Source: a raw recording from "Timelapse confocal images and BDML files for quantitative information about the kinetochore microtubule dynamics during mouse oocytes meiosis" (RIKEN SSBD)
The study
The recordings come from work on how Aurora B/C kinase and the phosphatase PP2A-B56 regulate kinetochore-microtubule attachment in live mouse oocytes in meiosis I.

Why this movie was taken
It is one of a series filmed to follow kinetochores and chromosomes in an experiment with the Aurora B/C inhibitor AZD1152. The archive labels every oocyte in the series as treated, but controls may be included, so this oocyte's treatment is unconfirmed; dose and time of addition are unknown. Green: mEGFP-CENP-C (kinetochores). Red: H2B-mCherry (chromosomes). Microtubules are not labelled. Each frame is a maximum projection of 17 confocal planes 1 µm apart, so depth is lost and objects at different depths can overlap. The field is 30 µm wide (0.059 µm per pixel, enlarged 2x), not the whole oocyte. There are 91 consecutive time points in three joined segments; the interval and real times are unknown. File order was reversed, by inference, to play forwards. The field was apparently re-centred during imaging: sudden whole-field shifts are probably not chromosome movement, and chromosomes can leave the imaged volume. Contrast is fixed, with no registration or bleaching correction; faint speckle is noise.

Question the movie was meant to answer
How do the kinetochores and chromosomes of this oocyte change in position and arrangement over the recording?

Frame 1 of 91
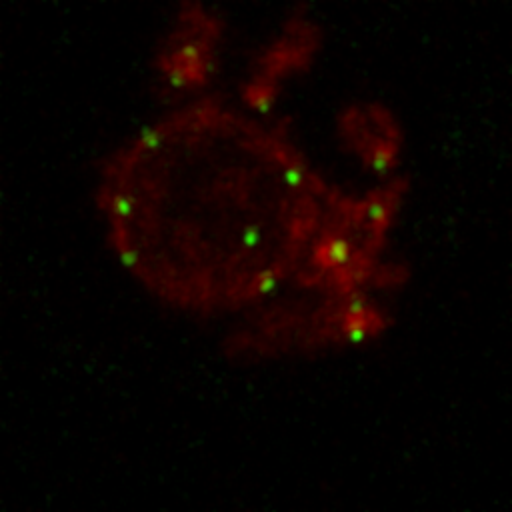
This mouse oocyte still appears to be in late prophase I, before or around nuclear envelope breakdown. Its chromatin is decondensed and wraps a rounded body about 11 µm across, most likely the nucleolus, which excludes H2B and so leaves a dark core inside a shell. Looser H2B-labelled strands extend away from the shell, consistent with partly condensed chromosomes in the nucleus.

A mouse oocyte carries 20 bivalents, each a pair of homologues joined by crossovers, and so 40 sister-kinetochore pairs. Only about 15 CENP-C foci are visible, so many centromeres are probably clustered, overlapping in projection or outside the volume. Several foci sit on the nucleolar rim and others lie beside dense H2B patches, probably chromocentres of pericentromeric heterochromatin. The focus within the ring may lie on the nucleolus's upper or lower surface.

Normally, the chromosomes condense, the nuclear envelope breaks down and microtubules capture the kinetochores, pulling homologues toward opposite poles until bivalents align. Aurora B/C destabilises incorrect attachments and PP2A-B56 opposes it, so AZD1152 should test error correction, if this oocyte received it. Nothing here resembles a metaphase plate; kinetochore positions still follow nuclear architecture, giving a baseline before spindle forces take over.

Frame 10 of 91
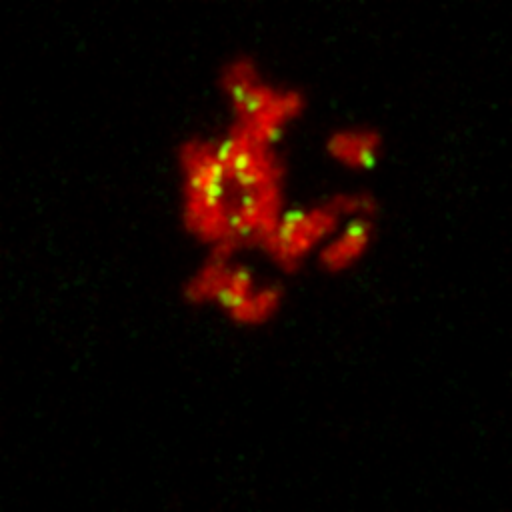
The oocyte has probably passed through nuclear envelope breakdown and entered early prometaphase I, although nothing here marks the envelope. The nucleolar shell shrank slowly at first, then collapsed between frames 5 and 7, leaving only a gap of about 1 to 1.5 µm. That fits Cdk1-driven nucleolar disassembly, known from other oocytes. The outlying chromosomes were drawn in with it, so the longest span of the group fell from about 22 to 16 µm. This resembles the actin-driven clustering that gathers chromosomes after envelope breakdown in human and porcine oocytes (PMC10014578), but condensation alone could also shorten the strands, and actin is not labelled. The chromatin condensed into dense, short bodies, and H2B brightened as the same DNA packed into less volume.

CENP-C foci became more numerous, now roughly two dozen. Single foci on the shell were splitting into doublets and clusters by frame 5, so grouped centromeres probably separated, supporting the earlier clustering idea. Many kinetochores line the gap while the chromatin extends outward, probably a legacy of their attachment to the nucleolus, though early microtubules inside could also hold them there. Some chromosomes remain apart from the main mass, with kinetochores near their ends, as expected for telocentric mouse chromosomes. No plate or clear biorientation has formed.

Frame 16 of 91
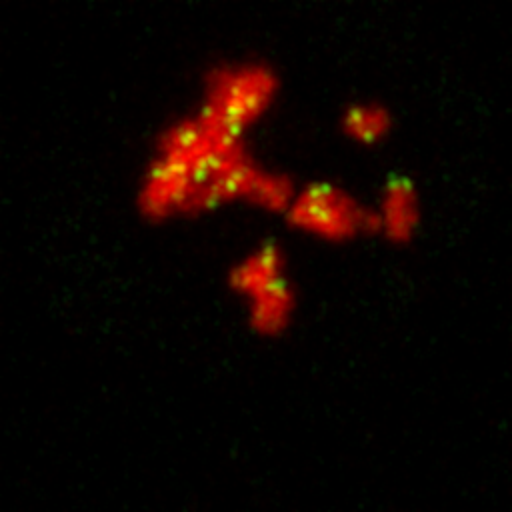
The oocyte is now in early prometaphase I, and its chromosomes are starting to spread apart. The main mass and the rightmost bivalent moved in opposite directions, widening the group from about 12 to 16.5 µm along that axis while its other dimension stayed near 16 µm, so field drift cannot explain it. The lower group lost its link to the main mass by frame 11, then turned. The group was most compact around frames 12 and 13, when its longest span was about 15 µm, and widened after that. Growing microtubules probably push the chromosomes outward.

The last nucleolar gap closed around frame 13 or 14, and the kinetochores lining it scattered within the chromatin as single foci, now roughly 30 in all. This favours a nucleolar legacy for their earlier grouping, though microtubules may have helped free them.

Several outlying kinetochores now face the chromatin-free space between the groups, with arms trailing outward, possibly because microtubules fill it. The upper isolated bivalent's clustered signal resolved into two foci about 1.3 µm apart, while the rightmost bivalent keeps its pair at one end. Neither shows stable biorientation, and no plate has formed.

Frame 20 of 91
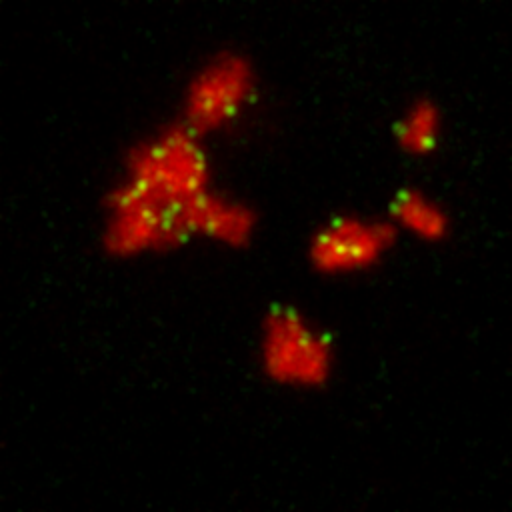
The chromosomes keep spreading apart and are taking up a hollow, ring-like arrangement with their kinetochores facing the centre. The group grew from about 16 to 20 µm across in both directions, so it is expanding rather than drifting. The link between the main mass and the right-hand cluster broke, leaving a gap of about 3.4 µm that opened mostly by frame 19, and a neck formed below the mass's upper lobe.

The lower group's two bodies came side by side by frame 18, each with CENP-C foci at its inner end. The rightmost bivalent tilted its paired kinetochores inward, and more foci line the main mass's inner edge. This strengthens the case for a microtubule-filled centre that holds kinetochores near its surface and pushes arms outward, as known from other mouse oocytes.

The upper isolated bivalent's foci drew together by frame 19, then separated to about 1.8 µm as it turned, so its attachments are probably still changing. Most isolated bivalents keep their foci on one side, so stable biorientation is not evident.

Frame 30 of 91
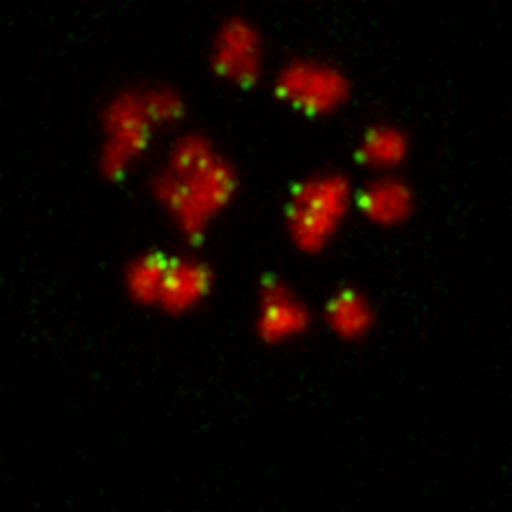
The oocyte is now separating its bivalents from one another rather than spreading the whole group, which has stayed about 18 to 20 µm across. The main mass shed its upper lobe by frame 22, which became two bodies by frame 23, then split into upper, central and lower clumps. The lower group notched from frame 23 and parted into two by frame 30. About ten bodies remain, several still holding more than one bivalent, and nearly 40 CENP-C foci are countable.

Most outer bivalents point both kinetochores inward. The upper right one rotated to do so, and the rightmost one's pair merged into one bright focus. This resembles the ring-like "prometaphase belt" around a microtubule ball known from other mouse oocytes; the inner clumps may lie above or below that ball in projection.

In one lower bivalent, the foci separated to about 2 µm, with one leading inward, possibly early stretching. Stable biorientation is still not evident, and nothing yet reveals an inhibitor effect.

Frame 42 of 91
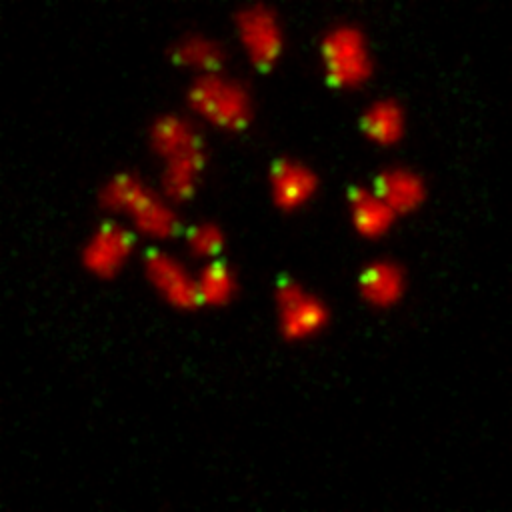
The oocyte has finished most of its bivalent individualisation: about ten bodies have become about 16, still within a group about 20 µm across. The left inner clump thinned, then divided by frame 36, and its pieces moved to the ring's upper and left sides. The right inner body narrowed to a bridge from frame 36 and separated by frame 42. The lower left group broke up in steps, releasing round bodies by frames 36 and 38. By frames 38 to 40 the ring's centre was nearly clear, supporting a prometaphase belt around a microtubule-filled ball.

Some bivalents now look stretched. One from the lower left group has CENP-C foci at opposite ends, about 3.8 µm apart, the best candidate yet for biorientation. The triangular lower bivalent's spacing fluctuated between about 1.8 and 3.1 µm, probably as its attachments changed or it tilted. Most rim bivalents on the right still keep both kinetochores inward.

After frame 40, the left side of the ring drew into a slanting row, possibly as the microtubule ball began to change shape. There is no metaphase plate.

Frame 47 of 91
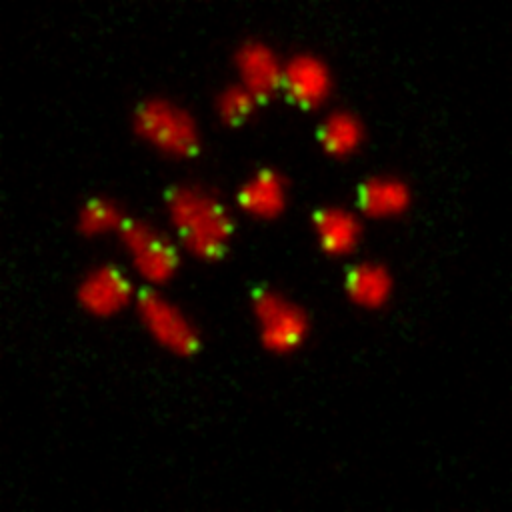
The oocyte keeps its prometaphase belt, but bivalents on the ring are changing partners. At the top, a dim small bivalent passes its larger neighbour and the right-hand bivalent closes in, so three now meet with their kinetochores facing inward. The touching pair on the right separated by frame 44. The slanting row noted earlier loosened and the ring rounded again, which weakens the idea that the microtubule ball was changing shape.

The stretched lower-left bivalent is now free of the round body beside it, which moved to the row above by frame 45. Its CENP-C foci stay at opposite ends, 4.0 to 4.3 µm apart from frame 43 on, which strengthens the case for biorientation under sustained tension. The triangular bivalent's foci widened to about 3.3 µm on a nearly parallel axis, possibly an early hint of a shared spindle axis.

The central bivalent turned its kinetochores leftward, about 1.8 µm apart. Most right-hand bivalents remain inward-facing and there is no plate.

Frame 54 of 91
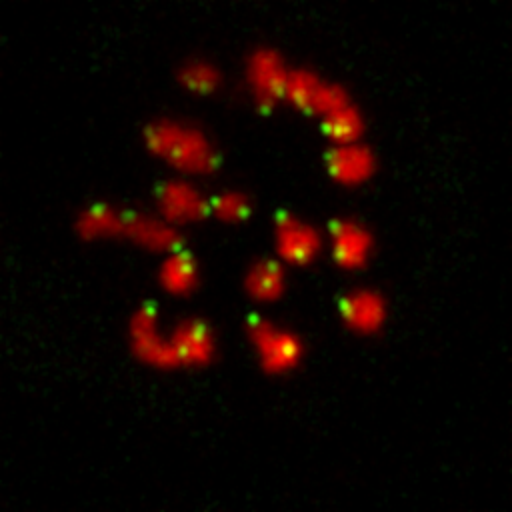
The oocyte is still individualising its bivalents and turning them on the spindle mass, without building a plate. The large left inner clump elongated, then parted between frames 52 and 53 into three bodies, each with two CENP-C foci. The oocyte probably now has close to its expected 20 bivalents resolved.

The central bivalent rotated as its foci spread from about 1.8 to 2.5 µm, briefly touched its right neighbour and parted again. It may be moving from both kinetochores facing inward toward biorientation. Several left and lower bivalents now have roughly parallel kinetochore axes, a tentative sign of an emerging spindle axis.

The stretched lower-left bivalent met the round body beside it by frame 48, and by frame 51 the pair formed a hook. If I have tracked it correctly, its bend argues against the sustained tension I inferred earlier. The triangular bivalent also shortened to about 2.7 µm, so attachments or tilt still vary.

Upper-right bivalents crowded into an arc with kinetochores inward, so the belt persists. No inhibitor effect can be inferred.

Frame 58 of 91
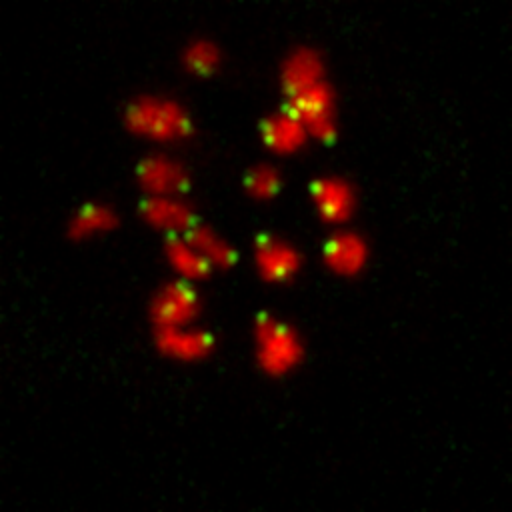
The oocyte is converting several inward-facing bivalents to an apparently bioriented state. The round left bivalent held both kinetochores on one side until frame 55; by frame 57 its body had lengthened with CENP-C foci at opposite ends, about 2.6 µm apart. The small bivalent beside the central one went from about 1.0 to 2.4 µm by frame 57, then shifted about 1.5 µm left to lie nearly parallel to it. One kinetochore of each probably captured microtubules from the opposite side, although rotation from depth could widen the spacing too.

The left-hand bivalents now stack in a column with roughly parallel kinetochore axes across it, strengthening the case for an emerging spindle axis. The small dim bivalent left this column for the centre.

Conversion is uneven. The triangular bivalent shortened from about 2.6 µm at frame 55 to 1.8 µm at frame 56 and 1.3 µm now, with both kinetochores inward, so its stretch was not stable. Right-hand bivalents still face inward, the hook remains bent, and the upper-right arc folded into a compact cluster. There is no complete plate.

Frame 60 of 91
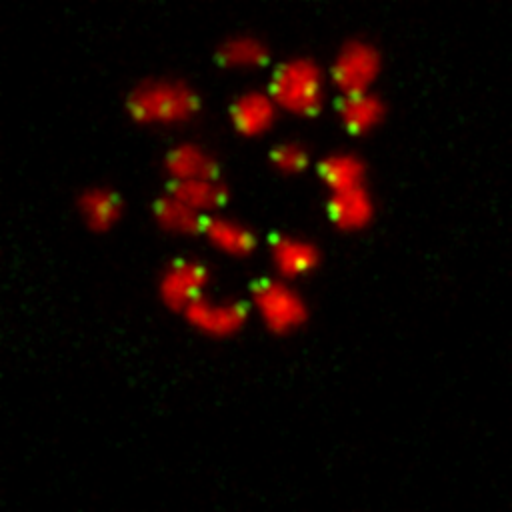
The oocyte is converting another bivalent toward biorientation. The small bivalent at the top had both CENP-C foci on its inward side, about 0.6 µm apart. They separated to about 2.0 µm by frame 59 and 2.5 µm now, while its body lengthened. Its axis lies roughly parallel to those of the left column, supporting a shared spindle axis, although rotation from depth could contribute.

Two bivalents at the base of that column overlapped in frame 59, then came to lie end to end. If brightness identifies them correctly, they slid past each other by about 4 µm while keeping 2.6 to 2.9 µm between their kinetochores. Such opposed sliding suggests bivalents moving along the spindle axis with both ends probably attached.

The compact upper-right cluster broke apart. The right-hand pair touched, and the triangular bivalent's foci closed to about 0.6 µm, all still facing inward. Conversion therefore remains uneven, without a plate.

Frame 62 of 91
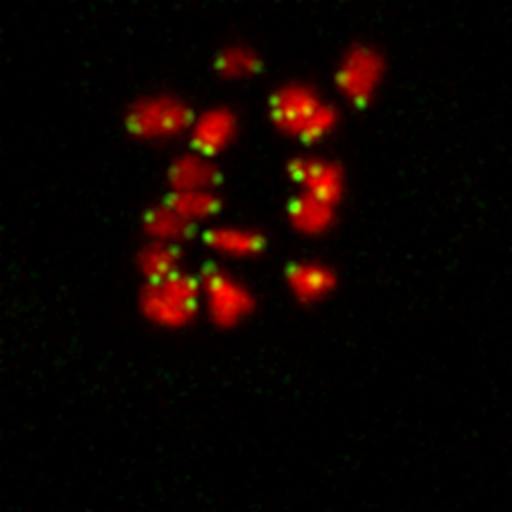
The oocyte is drawing its outlying bivalents inward along the likely spindle axis, and the belt is narrowing into two rows beside a clear lane. The group shrank from about 18 to 15 µm along that axis but changed little across it. The isolated left bivalent travelled about 4.7 µm to the hook, mostly by frame 61, while the triangular bivalent moved about 3 µm the other way and the right-hand pair about 2 µm inward. These opposing moves rule out drift and suggest early congression.

The brighter of the end-to-end bivalents swung nearly parallel to the bivalents stacked in the column, keeping its CENP-C foci about 2.9 µm apart, which supports biorientation under tension.

Other attachments still look unsettled. The hook's two bivalents drew together and now overlap as one compact body with four foci, its far kinetochores drawn back about 3 µm. The round upper bivalent joined the column's top with both kinetochores facing one side. The small central bivalent, if followed correctly, moved away to the right-hand pair. There is still no single plate.

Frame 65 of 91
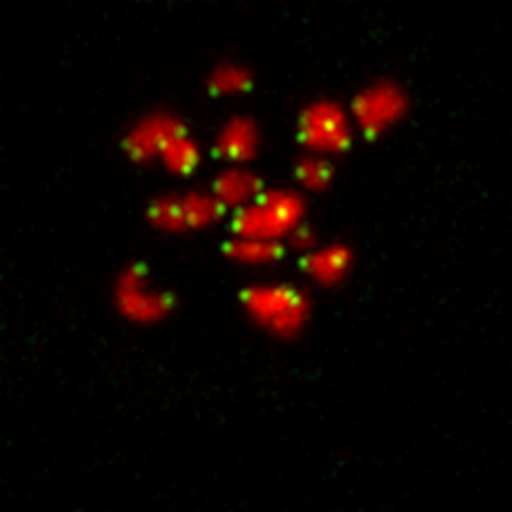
The oocyte is exchanging bivalents across the spindle mass, so the two rows have broken up and the clear lane has closed. The bright right-hand body moved about 3.4 µm inward relative to the slim central bivalent, while a piece of the upper-right cluster crossed to the left with its kinetochores still close together. A dim bivalent, probably the one that had stood isolated on the left, appears to have travelled the other way, past the slim one. These opposing moves probably reflect motor-driven sliding along microtubules, before stable end-on attachment.

Orientation is mixed. The slim bivalent holds about 3 µm, consistent with biorientation. The compact lower-left body broke up in one frame, leaving the C-shaped bivalent behind; a third body then stood beyond the triangular one, so the round and triangular bivalents may have changed places and cannot be told apart with confidence. The one lying between kept its CENP-C foci merged at frame 63, then opened them to about 2.3 µm by frame 64, so a bivalent with both kinetochores on one side can spread them within a frame.

The C keeps its kinetochores about 2.5 µm apart at its tips, but its bend suggests little tension. It now lies apart, and the group is again about 17 µm along the likely axis, so congression is not steady and there is no plate.

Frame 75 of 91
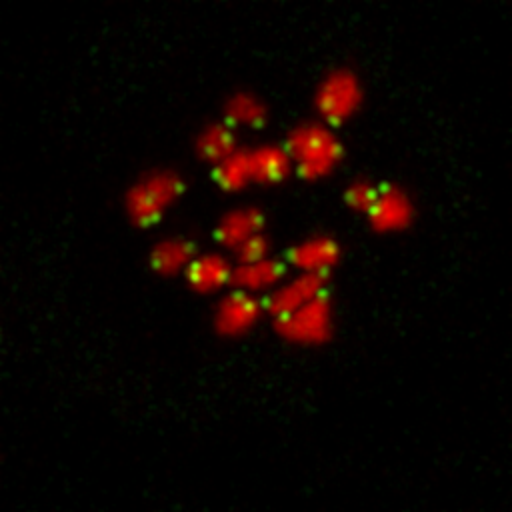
The oocyte appears to have brought its C-shaped outlying bivalent back under tension. By frame 67 the C had straightened into a rod and moved about 4 µm toward its neighbours, as its CENP-C foci spread from 2.5 to 3.8 µm. If I have followed it correctly through the overlaps, it then crossed to the right of the lower group, keeping roughly 3.4 to 4 µm between its kinetochores. Such sustained stretch during travel suggests biorientation, so the slack inferred at frame 65 was temporary.

Several lower bivalents lie side by side with roughly parallel axes, while the upper ones form an arc across a clear lane, many with both kinetochores still facing inward. The upper-left bodies clumped by frame 70, then parted again, so this side remains unsettled.

About 40 CENP-C foci are now countable, matching 20 bivalents. At the right edge, two bivalents now touch: a small dim one that had hung below the upper-right cluster, and a bright one that apparently left the lower right group between frames 73 and 74. Their four foci lie close together, facing inward, so the outward move was not toward biorientation. The group remains about 17 µm wide, without a plate.

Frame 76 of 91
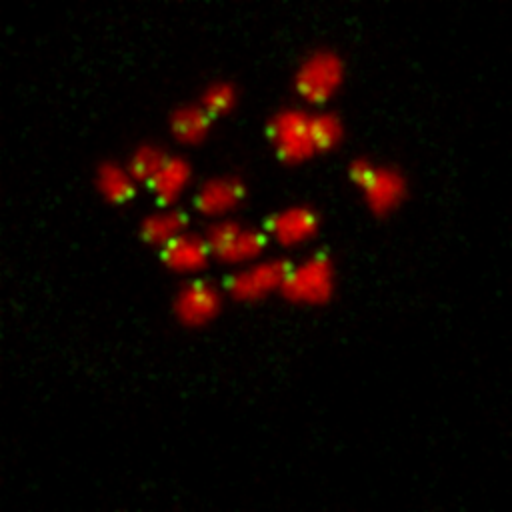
The oocyte is redistributing its unoriented bivalents while the stretched ones largely hold their places. The touching pair in the upper arc appears to have split: one bivalent moved about 3 µm into the left group, keeping its two CENP-C foci together, and the other probably moved about 4 µm the opposite way to join the upper-right cluster. These are displacements relative to their neighbours, beyond a whole-field shift. Bivalents with both kinetochores on one side probably lack opposing pull, so motors can carry them along the spindle surface. The group as a whole rearranged about as much in the preceding interval, so this is continuing traffic rather than a single jump.

By contrast, the central bivalent and its right-hand neighbour keep spacings of about 2.4 µm and nearly parallel axes, consistent with biorientation. The lower rod slid leftward past the triangular bivalent until they lay end to end, holding 3.6 µm between its kinetochores.

The two right-edge bivalents now overlap, with their kinetochores drawn together and facing inward. The group widened slightly to 18 µm, without a plate.

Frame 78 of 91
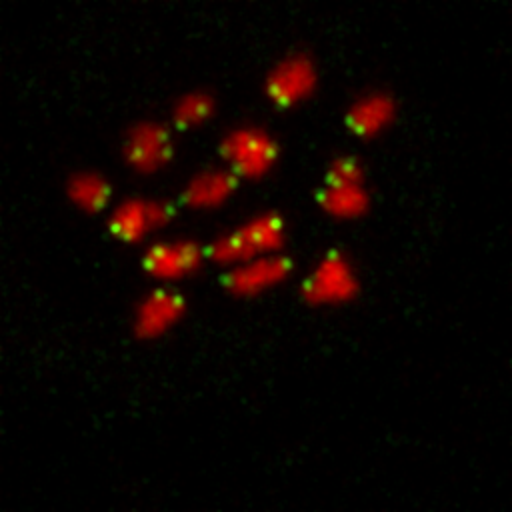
The oocyte is strengthening a shared spindle axis in its middle while unoriented bivalents still move around the edge. The central bivalent's CENP-C foci spread from about 2.4 to 3.1 µm, mostly after frame 77, and its body lengthened. Below it, its right-hand neighbour and a lower bivalent slid into an overlapping, end-to-end line, which tilted parallel to the rod beneath. The rod holds about 3.6 µm. Such parallel, stretched bivalents are consistent with biorientation under opposing pull, although tilt from depth could add to the central one's change.

By contrast, one bivalent left the upper-right cluster by frame 77 and ended about 7 µm from its former neighbours, with both kinetochores still facing inward. Motor-driven movement along the microtubule surface probably explains this. The bottom-left bivalent also remains inward-facing, its arms trailing outward.

The two right-edge bivalents separated enough to show four foci again, still facing inward. The group is about 19 µm wide, without a plate.

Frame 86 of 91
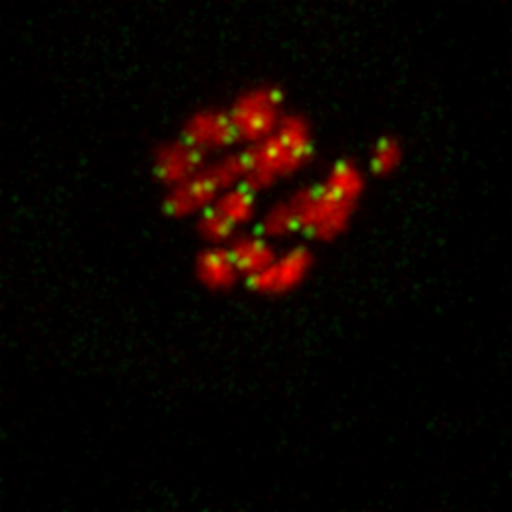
The oocyte is gathering its scattered bivalents into one compact group, the strongest congression so far. The group held at 19 to 20 µm across until frame 82, then bivalents moved in from opposite sides, leaving a main mass about 12 µm wide by frame 86. The belt's open centre has largely filled, probably as the microtubule ball becomes a bipolar spindle and more kinetochores gain opposing attachments; overlap in projection may exaggerate the packing.

Orientation supports this. The left outlier joined the upper-left body by frame 83, and its CENP-C foci, once about 0.7 µm apart and facing inward, now appear about 2.3 µm apart. If brightness identifies it correctly, the triangular bivalent has become a rod with foci about 3 µm apart. Their axes roughly match the shared spindle axis.

One small bivalent left the right-edge pair by frame 81, confirming there were two. It remains outside with both kinetochores inward, so congression is incomplete. The bivalents remain staggered along the likely axis, not in a single plate.

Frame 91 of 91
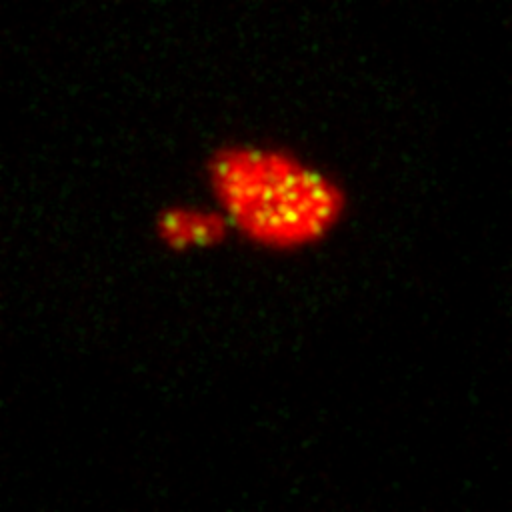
The oocyte has drawn nearly all its bivalents into one compact mass, completing the gathering seen by frame 86. At frame 87 they still ringed a gap and the small outlier had reached the group. The gap filled by frame 88, and by frame 89 the outlier had merged into an oval about 8 by 6 µm that persists to the end. H2B is brighter, probably because the chromatin is packed more tightly; the area it covers fell by nearly half from frame 86.

What drew them together is not shown. Congression onto a bipolar spindle could do it, but many CENP-C foci are scattered across the mass rather than in two facing rows. It could be a plate viewed nearly along the spindle axis, yet kinetochore axes lay in the plane of view at frame 86, so the spindle would have had to turn within about three frames. Chromosomes clumping without proper alignment fit at least as well, and biorientation can no longer be judged bivalent by bivalent.

A small body with about four foci, probably two lower-left bivalents, stays beside the mass, so alignment is incomplete. The bodies are too unequal to suggest anaphase, and the foci do not multiply as they might if sister kinetochores were separating, though crowding would hide some. With treatment unconfirmed, the failure cannot be assigned to AZD1152.

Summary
In meiosis I, the oocyte must attach the two homologues of each of its 20 bivalents to opposite spindle poles. In early frames, partly decondensed chromatin wrapped a probable nucleolus, with CENP-C foci on its rim. Between frames 5 and 7 this shell collapsed, consistent with nuclear envelope breakdown, and the chromatin condensed. The chromosomes first drew together, from a longest span of about 22 µm to 15 µm by frames 12 to 13, then spread to about 21 µm by frame 20, probably pushed by microtubules. By frames 30 to 42 the bivalents had separated into a prometaphase belt, most with both kinetochores facing inward.

From about frame 42, and more widely by frame 58, some bivalents lengthened with kinetochores at opposite ends, suggesting biorientation. This was uneven: some stretches relaxed, while other bivalents stayed inward-facing or moved several µm. Roughly 40 foci at frame 75 match 20 bivalents. After frame 82 the bivalents gathered, forming an oval mass about 8 by 6 µm by frame 89, with a small body still outside at frame 91. Anaphase was not seen.

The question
The movie answers this partly. Kinetochores went from nucleolar clustering (frame 1) to scattered foci (16), an inward-facing ring (30 to 42), mixed orientations with a tentative shared axis (58 to 78) and a compact group (86 to 91). The early gathering, spreading, individualisation and final compaction are clear. Biorientation is inferred from kinetochore spacing and bivalent shape; projection hides tilt, and microtubules are unlabelled. In other mouse oocytes the belt sits at the rim of the future spindle equator (PMC12457643), so a ring seen face-on would have its spindle pointing toward the viewer, whereas the later parallel axes lie in the plane of view. Either the spindle turned, or its axis was not yet fixed. The final mass could be a plate viewed nearly end-on or a misaligned clump; the end-on reading needs another quick turn. Individual tracks through overlaps are tentative, and without real times no rates can be given.

Two other oocytes of the series that were followed longer ended differently, with chromatin strung out in bands, one after a side-on plate and one after most bivalents stayed scattered. The oval mass is therefore not a common end state of the series. Unconfirmed treatment in all of them prevents any conclusion about Aurora B/C.

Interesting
1. Kinetochore stretch appears reversible. The triangular bivalent, followed without a break, went from about 3.3 µm (frame 47) to 0.5 µm (60). A bivalent with merged foci then opened to 2.3 µm between frames 63 and 64, but whether it was the same one is uncertain. Attachments may be lost and regained. Confidence is moderate for the loss, because tilt could contribute, and low for recovery in the same bivalent. Three-dimensional tracking with labelled microtubules, and cold-stable fibre staining, would test this.

2. Inward-facing bivalents moved several µm past stretched neighbours (frames 75 to 78). Lateral, motor-driven sliding along microtubules could carry them before end-on attachment; lateral attachments do predominate during bipolarisation in mouse oocytes (PMC7253481). Confidence in the movement is moderate and in the mechanism low. Faster imaging with labelled microtubules, then inhibition of CENP-E or dynein, would help.

3. Gathering came late and abruptly (frames 82 to 89), leaving probably two bivalents beside the mass. A spindle-wide change, such as bipolarisation, may have completed congression, or chromosomes may have clumped. Confidence is high for compaction and low for its cause. Original z-stacks with timestamps, spindle labelling and confirmed controls could separate these.

